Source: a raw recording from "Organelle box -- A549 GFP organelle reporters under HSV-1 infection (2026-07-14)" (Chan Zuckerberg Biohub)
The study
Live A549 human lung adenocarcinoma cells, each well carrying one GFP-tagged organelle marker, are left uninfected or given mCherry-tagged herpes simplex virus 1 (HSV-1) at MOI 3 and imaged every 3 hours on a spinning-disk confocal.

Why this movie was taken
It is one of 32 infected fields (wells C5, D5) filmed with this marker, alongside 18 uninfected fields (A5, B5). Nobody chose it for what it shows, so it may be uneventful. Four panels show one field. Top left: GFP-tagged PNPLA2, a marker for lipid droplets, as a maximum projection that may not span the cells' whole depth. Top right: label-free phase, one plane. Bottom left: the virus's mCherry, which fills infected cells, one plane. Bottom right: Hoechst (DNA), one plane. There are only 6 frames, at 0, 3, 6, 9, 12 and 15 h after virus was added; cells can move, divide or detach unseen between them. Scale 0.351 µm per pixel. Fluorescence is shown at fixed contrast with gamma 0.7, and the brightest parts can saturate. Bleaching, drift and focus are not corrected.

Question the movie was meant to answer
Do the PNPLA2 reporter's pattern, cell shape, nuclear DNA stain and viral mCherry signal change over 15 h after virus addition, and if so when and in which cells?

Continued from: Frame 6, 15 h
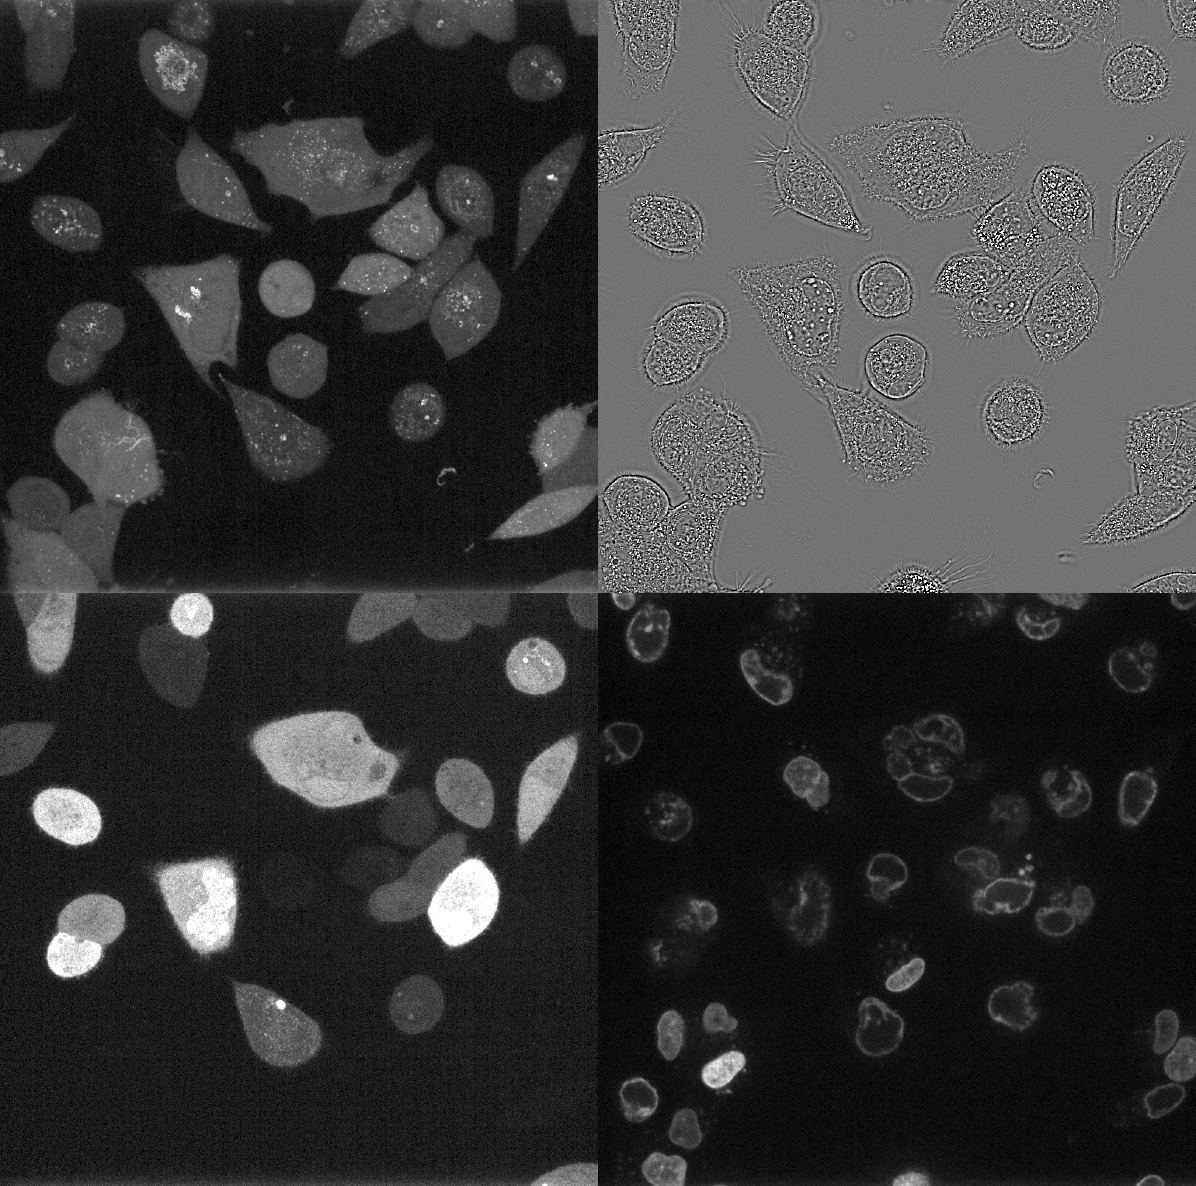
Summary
HSV-1 must deliver its genome to the nucleus and express viral genes before cells show mCherry. No cell was visibly positive at 0 or 3 h. Faint signal appeared in about six mostly rounded or contracted cells at 6 h, about thirteen were clearly positive at 9 h, and signal brightened and reached more cells through 15 h, so takeover was asynchronous.

Nuclei changed alongside this. Smooth, mostly filled Hoechst ovals became patchy at 6 h and, by 9 to 12 h, often a thin rim around a dim interior. This is probably chromatin displaced by viral replication compartments, which have no marker here but are known to push chromatin outward as they grow (PMC6832731).

Many cells retracted between 3 and 9 h, breaking up the patch; by 15 h they covered about 40% less area than at 0 h. One central cell and its neighbour became a single multinucleate body by 9 h, probably by fusion.

PNPLA2, the droplet-surface lipase, lost many bright puncta after 0 h while its diffuse pool persisted. Later patterns diverged among cells into scattered puncta, networks, a cluster in a nuclear bay or a few large bodies.

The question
Mostly answered. mCherry clearly rises, first faintly at 6 h and strongly at 9 to 15 h, in the top-edge, upper-right, left and multinucleate cells early and other central cells later; most lower-left cells stay negative. Hoechst margination is clear at 9, 12 and 15 h, mainly but not only in mCherry-positive cells; three uninfected fields, whose cells divide, show no comparable spread of rimmed nuclei. Those cells also spread toward confluence instead of contracting, and two other infected fields contract as here, so the retraction is probably caused by virus exposure, although it begins before detectable mCherry and includes negative cells. The early loss of bright PNPLA2 puncta occurs without virus as well, so it cannot be credited to infection. The later networks were not seen in the uninfected fields but recur in the other infected ones, so they probably accompany infection.

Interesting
1. Chromatin margination can precede or lack mCherry. A rounded lower-left cell, an exception to its evenly stained neighbours, has a rimmed nucleus from 9 to 15 h without clear mCherry; the round central cell, rimmed by 12 h, is only barely positive at 15 h. The reporter may lag, or some virus may not express it. Moderately sure of the mismatch, unsure of the cause. Test by staining ICP4 and ICP8 in the same cells.

2. Fusion appears selective. The multinucleate cell shares mCherry evenly although only one partner was faintly positive at 6 h, and the newcomer's nucleus marginates after the other three; yet the touching left pair keeps a sharp boundary at 12 and 15 h. Fusion is likely but unseen, and three of the four nuclear profiles predate it. Test with membrane dye, minute-scale imaging and gB-deficient virus.

3. PNPLA2 networks are transient: the lower-central cell has one at 12 h but not 15 h, and a negative lower-left cell shows threads at 15 h. The reporter may visit the ER or mitochondria, or droplets may align. The pattern is clear, its identity unknown. Test with BODIPY and organelle co-labels in infected and uninfected cells.

